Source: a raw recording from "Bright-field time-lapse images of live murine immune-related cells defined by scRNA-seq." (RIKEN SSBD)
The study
The depositors filmed single live mouse cells, isolated them with an automated cell picker and profiled them by single-cell RNA sequencing, which gave each cell its type. One set covers three cell lines (T cell, leukemia, hematopoietic progenitor), the other primary blood CD4+ T, CD8+ T and B cells.

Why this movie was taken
It is one of many recordings in a collection pairing label-free movies with sequencing-defined cell types; it was not chosen for any event and may be uneventful. It shows one leukemia-line cell; the three lines were imaged as a mixture (inferred from the file name). Greyscale transmitted light, one focal plane, Nikon Ti2-E, 20x objective. There is no reporter: brightness is optical contrast and depends on focus. 30 frames, 1 min apart, 0 to 29 min, none dropped or averaged. Single panel, 32 x 32 µm, enlarged 4x from 100 x 100 px (0.08 µm per pixel as shown), with one fixed contrast. The crop appears re-centred on the cell in each frame (inferred), so travel cannot be read and surrounding objects may shift. No treatment, stimulus or control is recorded; medium, temperature and substrate are unknown.

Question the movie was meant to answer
What do the outline, surface and internal texture of this cell look like in bright field, and do they change over 29 min?

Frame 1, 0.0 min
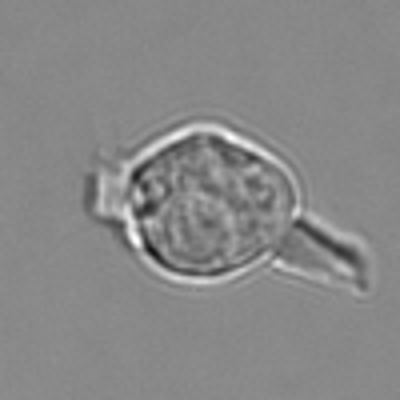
A single mouse leukemia-line cell is being filmed, typed by sequencing rather than by any dye, so contrast comes only from differences in refraction between membrane, cytoplasm and organelles. Such blood-derived cells usually combine a large nucleus with a thin actin cortex under the membrane. Myosin tension in that cortex tends to round the cell, while local actin assembly pushes out protrusions. With no stimulus recorded, the movie asks how shape, surface and internal texture behave on their own over half an hour.

The cell starts alive-looking and polarised, not at rest as a sphere. Its body, about 13 µm across, has a sharp, continuous edge with slightly angular shoulders, which suggests a cortex pulled toward attachment points. A broad, tapering sheet extends about 7 µm from one side and a short, blunt one from the opposite side. Both are nearly free of granules, as expected of thin, actin-filled lamellae that exclude organelles, and probably grip the substrate. Which is the front cannot be told from one frame.

Inside, a rounded, finer-textured region is probably the nucleus, set off-centre. Coarser granules, likely vesicles or mitochondria, crowd beside the short protrusion and toward the opposite side. I see no blebs or shrinkage that would suggest death.

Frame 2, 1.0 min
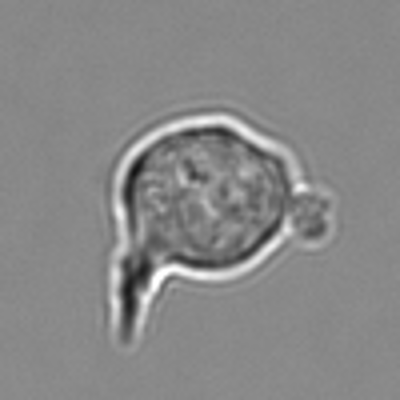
The cell remodels its surface within one minute, so the protrusions are short-lived structures rather than a fixed shape. The broad, clear sheet is gone; one side now carries a narrow, tapering process about 7 µm long, and the other a rounded, granular knob about 4 µm across. Actin disassembly and myosin contraction could collapse a thin sheet and pull it into a knob while new actin assembly extends a process elsewhere. Tumbling of the cell might also contribute, though simple in-plane rotation does not match the new angle between the protrusions. One frame per minute cannot settle which protrusion became which.

The speed weakens my earlier guess of firm attachment. The knob's texture suggests that it contains cytoplasm and perhaps organelles, like a contracted rear or a mature bleb, but a touching fragment is possible. The coarse granules have also rearranged, and the nuclear outline is less distinct, perhaps through a change in tilt or focus. The body keeps its size and continuous edge, consistent with a living cell.

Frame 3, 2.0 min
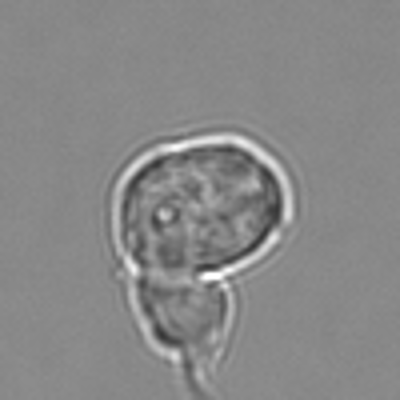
The cell now carries one large, cytoplasm-bearing lobe where the narrow process stood, about 7 µm wide and joined to the body through a neck of about 5 µm. The body's sharp edge is interrupted at the neck, so the two compartments are probably continuous. Cortical contraction may be pushing cytoplasm into the lobe, and the body has flattened to about 14 by 11 µm, but one focal plane cannot show whether volume moved. Alternatively, the same flattened protrusion was seen edge-on at 1 min and face-on now, which would weaken my view that the first sheet had collapsed.

The lobe's tip draws out into a thin strand leaving the field, perhaps a tether or retraction fibre still holding the substrate, so some attachment becomes plausible again. The opposite knob is gone, whether retracted, detached or turned out of view. A round, ring-edged inclusion about 2 µm across has come into focus near the neck, possibly a vacuole or lipid droplet.

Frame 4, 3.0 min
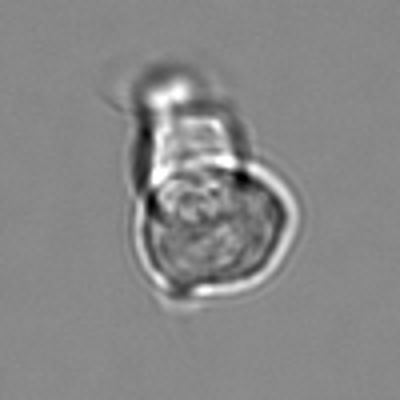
The cell is now extended out of the focal plane. A stout process, about 8 µm long and 6-9 µm wide, rises from or dips below the body on the side opposite the former lobe. Its reversed edge contrast and blurred tip, beside a body still in sharp focus, indicate a different height. This strengthens the case for three-dimensional tilting or swinging, perhaps of the same lobe, though retraction plus new outgrowth within a minute remains possible.

The old lobe and strand are gone from their site, leaving a small break in the body's edge with a thin fringe, perhaps a retraction remnant. Any hold there was therefore brief.

Coarse granules crowd at the process base, while the rest of the body looks finer and probably contains the nucleus. In other leukocytes, a contractile rear, the uropod, often lifts off the substrate and gathers organelles behind the nucleus; that may apply here, but polarity is unproven. The body looks smaller, about 12.5 by 10 µm, which tilt alone could explain. The ring-edged inclusion is no longer identifiable.

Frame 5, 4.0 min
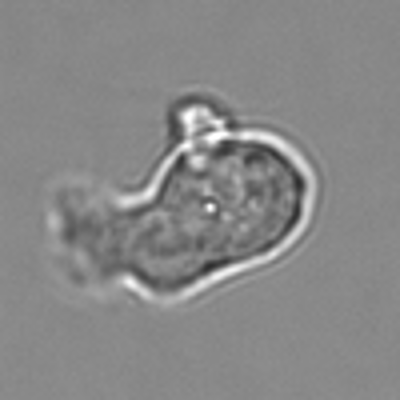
The cell now pushes a broad part of its body out sideways while the stout process seen a minute ago has mostly gone. A knob about 4 µm wide and 3-4 µm tall, with the same reversed edge contrast, remains at a similar place, probably the retracted remnant of that process, although tilt could also shorten it. The new extension, roughly at right angles to the knob, has granular texture continuous with the body and no internal boundary, so it is probably cytoplasm-filled rather than a bare lamella. Local cortical weakening or actin assembly could let contraction drive cytoplasm into it.

Its end is blurred and lacks a crisp rim, so it is either thin or at another height. Because two protrusions coexist, one lobe swinging around no longer explains the scene alone.

The larger, rounded end probably holds the nucleus, though no nuclear edge is clear. A refractile spot under 1 µm, perhaps a lipid droplet or dense granule, has come into focus. The in-focus edge stays smooth, with no sign of lysis.

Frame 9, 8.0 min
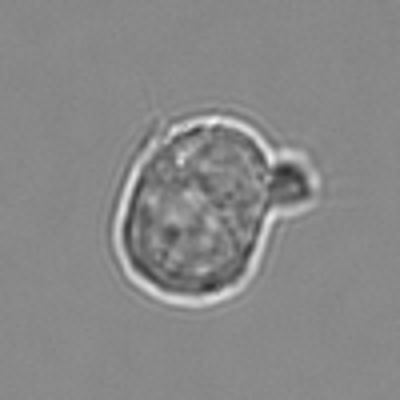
The cell goes through repeated rounds of protrusion and withdrawal, each lasting about a minute, and ends as a more compact oval. By 5 min the broad extension is gone and a clear, crisp-edged lobe about 7 µm long stands at a different angle. It is a stub by 6 min, and a fainter sheet of similar length appears at 7 min and is gone by 8 min. Their lack of granules suggests actin-rich protrusions, or blebs in the lobe's case, that organelles have not entered. Cortical contraction probably withdraws them, though turning could hide some.

A thin strand on another side persists from 5 to 7 min, and a 4-5 µm knob with a faint strand occupies that side at 8 min. This may be a retracting, tethered rear, but identity and attachment are unproven.

The refractile inclusion persists through 7 min, switching between spot and ring, so the ring at 2 min and spot at 4 min were probably one droplet or vacuole at different heights. The body edge remains intact.

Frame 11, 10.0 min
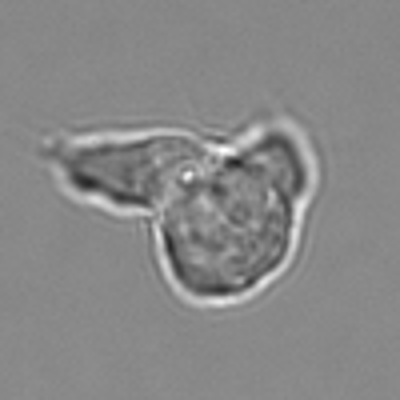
The cell breaks out of its compact shape within a minute, so rounding was a pause between bursts of protrusion. At 9 min a granular, sheet-like fold spreads from one side and a blurred protrusion rises out of focus on another. By 10 min the first side carries a crisp, tapering process about 8 µm long with a small bead at its tip, and the second a broad lobe. The fold probably filled with cytoplasm and lengthened through actin assembly and cortical pressure, though tilting into focus could contribute. The lobe may be the former knob, but continuity is uncertain.

The main body shrinks to about 11 µm across, consistent with cytoplasm entering the protrusions. At 9 min a finely textured, rounded region nearly fills it, bordered by a clear crescent, probably the nucleus beside a thin cytoplasmic rim or shallow bleb. The refractile inclusion sits at the process base, as it sat near the neck at 2 min; perhaps both extensions arose from the same organelle-rich side.

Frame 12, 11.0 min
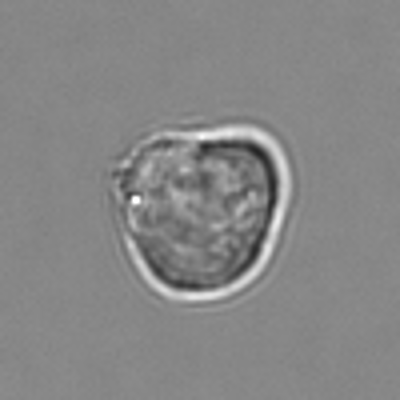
The cell pulls in both protrusions within a minute and returns to a compact, slightly angular shape, a second pause after the one at 8 min. The body widens from about 11 to 13 µm as the 8 µm process and the broad lobe disappear. This fits cytoplasm flowing back under cortical contraction, and supports the earlier idea that the protrusions had borrowed volume from the body. Tilting out of focus could hide part of a process, but would not by itself explain the wider body.

The side that bore the process keeps a ragged patch 1-2 µm across, probably membrane folds or short retraction fibres left by rapid withdrawal. The refractile inclusion, formerly at the process base, now lies beside this patch near the edge, so it probably still marks the same side. Elsewhere the edge is smooth and intact, the lobe's side now a rounded shoulder, with no sign of lysis. Granular texture fills the body, so the nucleus cannot be outlined.

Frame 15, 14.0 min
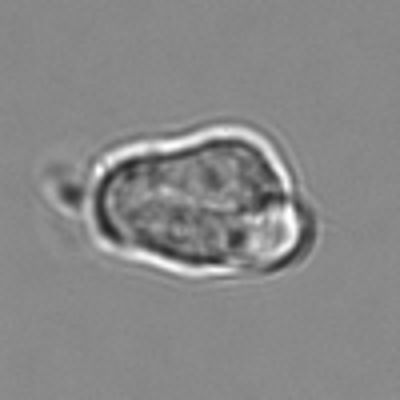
The cell restarts protrusion from the side that bore the ragged patch, then elongates. By 12 min that side has spread into a granular sheet about 7 µm long with finger-like folds at its tip, suggesting actin-driven ruffling at an active edge. I had read the patch as retraction debris; it may instead have been a site ready to regrow.

By 13 min a narrower, neck-like process with a ruffled tip stands at a new angle, while a smooth rod about 1 µm thick projects from the opposite side, overlapping the body and so attached above or below its rim. The rod could be a retraction fibre or slender tail. By 14 min both are gone; the body is about 18 by 12 µm, with a blurred knob at one end and an out-of-plane lobe near the rod's former site. Opposing front and rear activity may explain this axis, though tilting could contribute.

The refractile inclusion sat away from the process at 13 min and is not identifiable now, so it is a poor marker of side.

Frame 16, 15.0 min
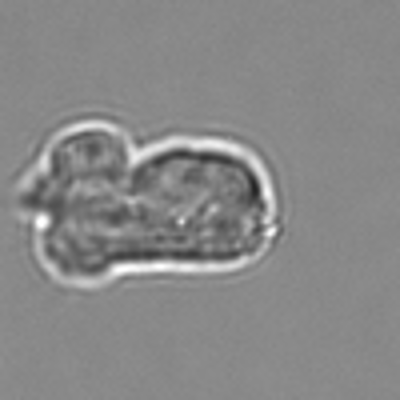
The cell strengthens its long axis by inflating one end and withdrawing at the other. At the end that carried the blurred knob, two rounded, granular bulges now flank it. The larger is about 7 µm wide and meets the body at a sharp cleft, so this end spans about 13 µm against a waist of about 8-9 µm. Granules inside show that cytoplasm has entered, unlike the clear sheets seen earlier. Smooth, rounded outlines suggest pressure-driven lobes, with contraction elsewhere pushing cytoplasm forward, though actin assembly may contribute.

At the opposite end, the out-of-plane lobe is gone, leaving a ragged patch 1-2 µm across like that at 11 min, perhaps folded membrane after retraction. Expansion and withdrawal at opposite ends favour a front-rear axis over tilting alone. Against the faint fixed texture of the empty background, the inflating end has moved outward about 2 µm and the withdrawing end about 3-4 µm the same way, so the cell has shifted toward its probable front. One step does not show sustained migration, and a non-migrating T cell of this collection jitters by 1-2 µm between frames. The knob persists in the notch beside a refractile bead, perhaps a tether or adhering fragment. A small refractile spot within the body may be the earlier inclusion.

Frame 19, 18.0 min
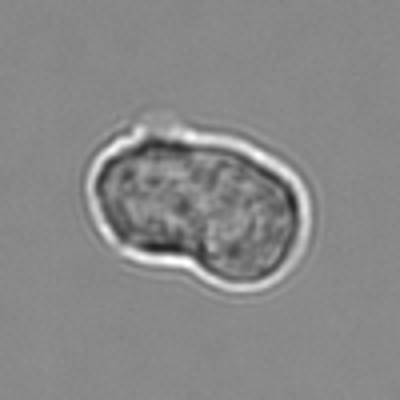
The cell carries its front-rear shape to an extreme, then pulls its front back. By 16 min the two bulges have merged into one broad end tipped with folded, blade-like ruffles, so actin assembly probably contributes more there than my pressure-driven reading at 15 min allowed. At the opposite end, the ragged patch has become a tuft with fine fibres, which favours retraction fibres and brief adhesion.

By 17 min the tuft is gone and the cell is about 26 µm long, with a waist of about 7 µm. Against the fixed background texture the front gained about 3 µm in this minute and the rear less than 1 µm, so the cell lengthens mainly by extending its front, even if the rear has let go. A rounded, textured region in the front half may be the nucleus. The refractile inclusion stays in the rear lobe, flipping from bright to dark as its focus changes. This resembles migrating leukocytes, which usually carry the nucleus forward (PMC12307229) and gather lysosomes in the uropod behind (PMC8184920).

By 18 min the cell has shortened to a bean about 18 by 11 µm. The front has drawn back about 7 µm while the rear has stayed in place, so the front was withdrawn, probably by contraction, rather than the tail catching up; tilt may add to the shortening. The bean still keeps a long axis, so polarity is not clearly lost. A small, clear cap on one shoulder may be a new bleb or a ruffle remnant, and one flank remains indented.

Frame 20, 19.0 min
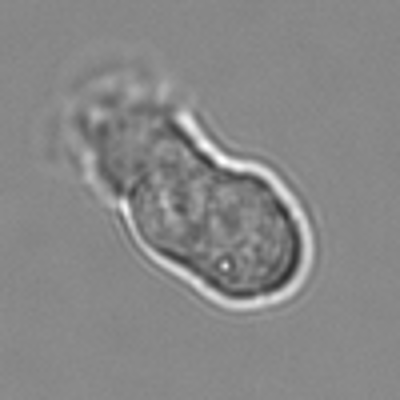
The cell resumes protrusion from one end and stretches from about 18 to 23 µm within a minute. The new extension, about 8 µm long and nearly as wide as the body, arises from the shoulder that carried the clear cap, so the cap was probably an early protrusion or an active ruffle remnant. Granular texture runs into its base, showing that cytoplasm has followed, while its tip is ragged and blurred. This suggests actin-driven ruffles at another height, though tilting may add to the apparent change.

The opposite end stays smooth and rounded, with shallow indentations on both flanks, perhaps where the cortex contracts and pushes cytoplasm forward. Against the fixed background texture the front regains about 7 µm and the rear follows by about 3 µm, so the cell body advances as well as stretching. The refractile inclusion remains in this rear lobe, flipping from dark to bright as its focus changes. With the inclusion again opposite the ruffled end, as at 17 min, the cell probably kept its polarity through the shortening.

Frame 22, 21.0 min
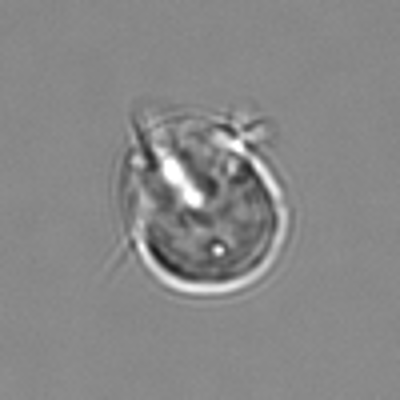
The cell withdraws its front in two steps and rounds up, yet seems to keep its polarity. By 20 min the broad ruffled extension has condensed into a granular lobe 6-7 µm across, set off from a smooth oval body by a continuous edge. That edge suggests a tight constriction or a lobe at another height, so cytoplasmic continuity is uncertain.

By 21 min the lobe is gone and the body is about 12 by 14 µm. The front edge has pulled back about 7 µm against the fixed background texture while the rear has held its place, as expected if cortical contraction withdrew the front. The body did not spread to take up the lobe's contents, and the cell's outline now encloses about a fifth less area, so it has probably thickened, or the lobe has swung above or below it. The former front is now disordered: a strongly refractile ridge about 4 µm long overlaps the body, a tuft sits on one shoulder and fine fibres leave the opposite flank. These are probably surplus membrane folds and retraction fibres. The rod at 13 min may likewise have been a fold seen edge-on rather than a tail.

The opposite end stays smooth and holds the refractile inclusion. Protrusion has come from the same side of the cell, give or take, since 9 min, which supports a persistent front and rear.

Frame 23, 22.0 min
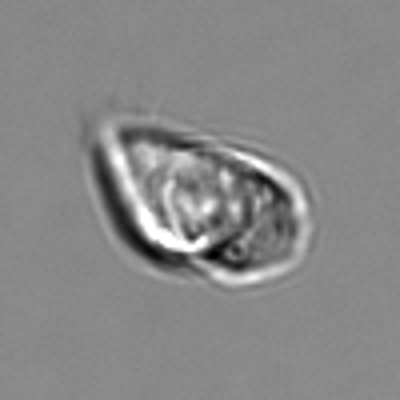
The cell ends its rounded pause within a minute by drawing out a new front, so compaction at 21 min was again temporary. It is now a teardrop about 20 by 11 µm, with its pointed end extending from the disordered side that held the refractile ridge and fine fibres. The ridge is no longer visible; its folded membrane may have been drawn into the new surface, although it may simply have turned out of view. Actin assembly at the tip, with cortical contraction pushing cytoplasm forward, could produce this broad, granular extension. Faint fibres at the tip fit thin ruffles or brief adhesion.

The front half shows reversed edge contrast while the rear half keeps its normal rim, so the cell probably slopes through the focal plane and its true length is uncertain. A sharp notch on one flank marks a constriction or overlapping fold. Beside it, in the smooth rear lobe, the likely refractile inclusion appears as a ring, supporting preserved polarity.

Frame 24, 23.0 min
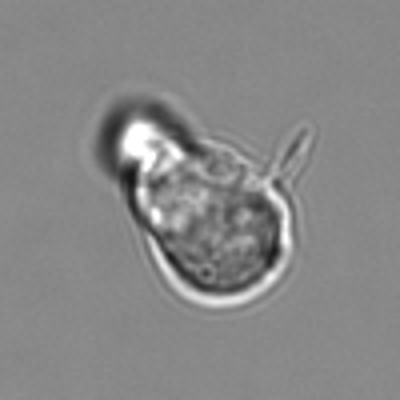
The cell collapses its broad front within a minute, leaving a strongly refractile knob about 5 µm across on a body about 11 by 13 µm. Cortical contraction probably returned cytoplasm from the extension to the body. The knob is blurred with reversed edge contrast, so it lies at another height; part of the front may simply have tipped toward or away from the viewer.

A straight, thin projection about 5 µm long and 1 µm thick now stands out from one flank, well away from the knob. Its two parallel edges and lack of granules fit a membrane blade seen edge-on or an actin-stiffened spike. Its sudden appearance at a flank, rather than at the smooth end, weakens the 13 min idea of a slender tail, though the two need not be the same structure.

The ring-like inclusion stays in the smooth, rounded end opposite the knob, supporting a rear that outlasts each collapse of the front. The body edge remains intact.

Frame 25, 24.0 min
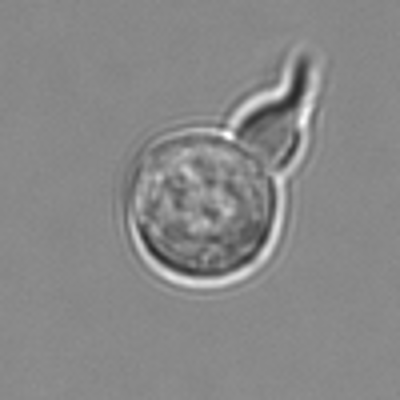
The cell collapses the refractile knob and rounds up almost completely, to a body about 12 µm across, while a clear, granule-free process about 9 µm long stands where the thin flank projection was. The near-circular, smooth outline suggests that cortical tension is now fairly even around the body, with actin activity limited to one site.

The process has a base about 5 µm wide that narrows into a bent tip. It may be the 23 min projection turned from edge-on to a broader view, favouring a membrane blade over a stiff spike, though growth probably contributed too. A faint body boundary crosses its base, so organelles seem held back, perhaps by a dense cortex or because the sheet is too thin. A bleb would also be clear, but the drawn-out tip fits it less well.

A small granular cluster lies roughly opposite the process, possibly the inclusion. The front has therefore probably shifted around the cell or rotated with it, leaving polarity uncertain. The edge remains intact.

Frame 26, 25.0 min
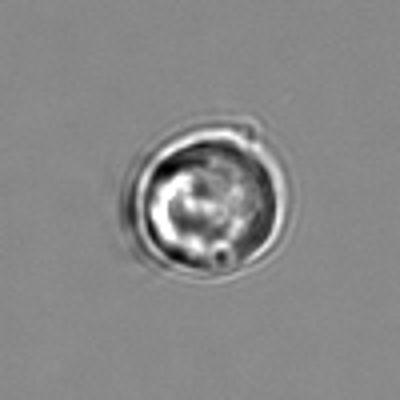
The cell withdraws its clear process within a minute and becomes nearly spherical, about 12 µm across, leaving only a nub 1-2 µm wide at the former base. The nub is probably leftover membrane from rapid actin disassembly and retraction. The body did not widen, as expected if the process was a thin sheet holding little cytoplasm. Its outline has if anything tightened, and the whole cell now covers about a quarter less area than a minute ago, the least so far, so it has probably rounded up into a taller ball.

The inclusion, now a dark core in a bright ring, sits where the granular cluster was at 24 min, so that cluster was probably the inclusion. Its steady place opposite the nub argues against a large rotation and favours true retraction.

Roundness in this plane may not mean rest. A strongly refractile crescent about 7 µm long has appeared inside one flank, with a dark shadow just outside it. The cell has probably raised a lobe or fold above or below the focal plane there, although a focus shift or the steeper curvature of a taller cell could sharpen the contrast. Condensation in a dying cell is possible, but the smaller outline is explained by rounding and process loss, and the intact edge gives no clear support for it.

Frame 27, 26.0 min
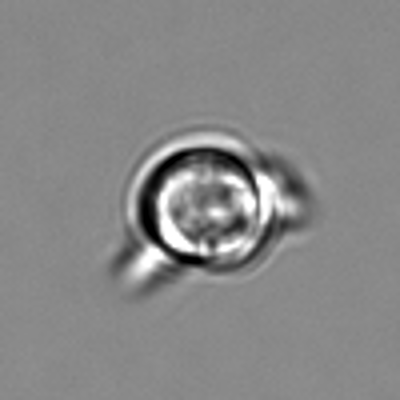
The cell breaks its near-spherical pause within a minute by showing two protrusions on roughly opposite flanks, while the body stays round at about 11-12 µm. One is a narrow process about 4-5 µm long next to the flank that held the refractile crescent; the other is a broader lobe about 6 µm wide, near but not at the former nub. Both are blurred, so they lie above or below the body's focal plane. Local actin assembly or pressure-driven bulging could produce them, but they may have been hidden over or under the body at 25 min and swung outward.

The crescent is now part of an almost complete refractile ring inside a thick, dark border. A focus or height change probably explains much of this, weakening my reading of the crescent as a fold and giving no support for condensation.

A dark spot, probably the inclusion, keeps nearly the same place between the protrusions, arguing against large in-plane rotation. Neither end is clearly the front, and the body edge looks continuous.

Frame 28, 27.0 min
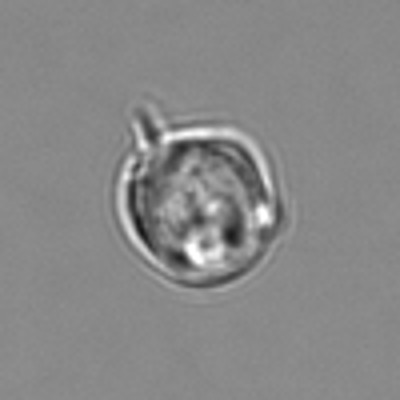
The cell withdraws both of its protrusions within a minute and starts a slender one elsewhere, so its cortex can shift activity between sites without the cell turning. The new process is about 3 µm long and 2 µm wide, clear and parallel-sided, and stands roughly a quarter-turn from the lost narrow one. Local actin assembly could have built it, though it may have swung up from above or below the body. A small fold interrupts the edge beside its base, while a refractile spot in a slight bump near the broad lobe's site is probably its remnant.

The inclusion, again a dark core in a bright ring, keeps its place, arguing against large in-plane rotation. The body widens to about 13 µm, perhaps from returned cytoplasm or flattening, though refocusing may contribute.

The thick dark border and refractile ring have vanished, supporting a focus or height change over condensation. A finer-textured, rounded region, partly bordered by a thin arc, is probably the nucleus.

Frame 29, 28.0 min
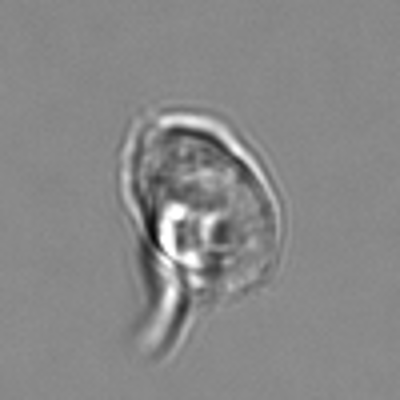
The cell leaves its rounded state within a minute, elongating to about 15 by 11 µm and showing a curved process about 8 µm long and 3 µm wide. The slender process of 27 min is gone, leaving only a small break in the edge near its site. The new one stands roughly opposite, on the same side as the narrow process seen at 26 min and missing at 27 min. Contraction may have withdrawn one while actin assembly or cortical pressure extended the other, or the process of 26 min never fully retracted and only left the focal plane for a minute. Its reversed contrast and blurred tip place it at another height, and the body's rim crosses its base, which fits a process swinging out from above or below.

Beside the base, a strongly refractile crescent about 4-5 µm long has appeared, probably folded membrane or an optical effect of steep curvature. The inclusion cannot be singled out among the coarse structures there, but it last lay near this end. A uropod-like tail would fit, but so would a new front, so the inclusion does not settle polarity.

The neighbouring edge has become ragged and lost its crisp rim, suggesting a thin, ruffling margin or tilt out of focus. Elsewhere the edge stays smooth, with no sign of lysis.

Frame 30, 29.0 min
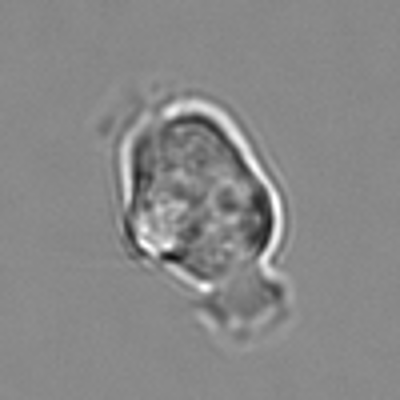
The cell withdraws its curved process within the last minute and opens a clear lobe about 7 µm wide and 5 µm long from the neighbouring edge that was ragged at 28 min. That edge was therefore probably an early ruffling margin, not just tilt. The body's rim is interrupted across a neck of about 4-5 µm, so lobe and body are probably continuous, yet granules stay behind. The frilled, blurred margin favours an actin-driven sheet, although a bleb released through a weakened cortex remains possible.

Only short refractile remnants of the crescent persist near the lost process, perhaps membrane folds left by retraction. A faint fringe outside the opposite end could be another thin sheet out of focus. A dark core in a pale ring, probably the inclusion, lies within the body toward the lobe-bearing end, so it still does not identify a rear.

Over 29 min this cell repeatedly exchanged protrusions, with brief rounded pauses and no sign of lysis. Against the fixed background texture it hardly left its start by 8 min, moved about 14 µm toward its protruding side by 22 min, and has since come back about 9 µm. The front that led this advance has not lasted, and the return could be passive drift of a rounded, loosely held cell.

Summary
This leukemia-line cell behaves as a tensed, restless cell. Contraction of its actin-myosin cortex probably rounds it up, while local actin assembly or cytoplasmic pressure pushes out protrusions that seldom last more than a minute or two. At 0 min it carries clear sheets on opposite sides. From 1 to 8 min it exchanges sheets, knobs and lobes all around its edge and goes nowhere, then compacts at 8 and 11 min. From 9 to 23 min its main protrusion keeps returning to the same side. During this phase it elongates with a ruffled end and an opposite, retracting end, reaching about 26 µm at 17 min, draws its front back to a bean by 18 min, and stretches again at 19 and 22 min, each time collapsing within about two minutes. Between 8 and 22 min the whole cell, rear included, advances about 13-14 µm toward that side, roughly 1 µm per minute. From 24 to 27 min the body stays nearly round, about 11-13 µm across, while protrusions switch sites, and by 29 min the cell has moved back about 9 µm. It elongates again at 28 min and carries a clear, frilled lobe at 29 min. The body edge shows no sign of lysis. Tilting through the single focal plane probably adds to several changes. Travel was read against faint fixed texture in the empty background; a non-migrating T cell of the collection read the same way stays within about 5 µm.

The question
The movie answers this partly. The outline clearly changes: polarised with sheets at 0 min, oval with a knob at 8, bean-shaped at 18, round with a tapering process at 24, and irregular with a clear lobe at 29. The surface alternates between smooth, taut edges (most of the body at 24 min) and ruffled, folded or fibre-bearing regions (16, 21 and 29 min). The interior is granular, and its pattern differs from frame to frame. A finer region, probably the nucleus, is visible at 0, 9 and 27 min, and a refractile inclusion recurs. Internal change is answered less well, because focus and tilt alter texture too. One cell cannot show what is typical of this line.

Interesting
1. The cell seems to hold one front for about 14 min, from 9 to 23 min, through repeated collapses, and advances only while it does; before and after, it protrudes at many sites. Other cells alternate such directed runs with poorly directed tumbles (zebrafish mesendoderm progenitors, PMC5010735), and T cells that lose their microtubules bleb at several sites and persist less (PMC2808253). Polarity may therefore be remembered, then lost. Confidence is good for the shared side and the advance, low for the mechanism and for whether the return after 22 min is active. Imaging myosin II and a front marker such as active Rac in 3D, with the uncropped field, would test it.

2. Some protrusions stay free of granules (0, 5, 24, 29 min), while others fill with them (15, 20 min). The cell may use both actin sheets and pressure-driven lobes. I am confident of the difference, less so of the mechanism. Labelling actin and membrane at one-second intervals, then inhibiting Arp2/3 or myosin II, would separate them.

3. A refractile inclusion switches between spot and ring in many frames. It lies toward the protruding side at 11 to 13 min but in the rear third from 15 to 23 min, as the body moves past it. It may be one lipid droplet, vacuole or lysosome; lysosomes gather in the uropod of migrating leukocytes (PMC8184920). Identity across frames is likely but unproven; its nature is a guess. A lipid dye, a lysosomal dye and focal stacks would identify it.

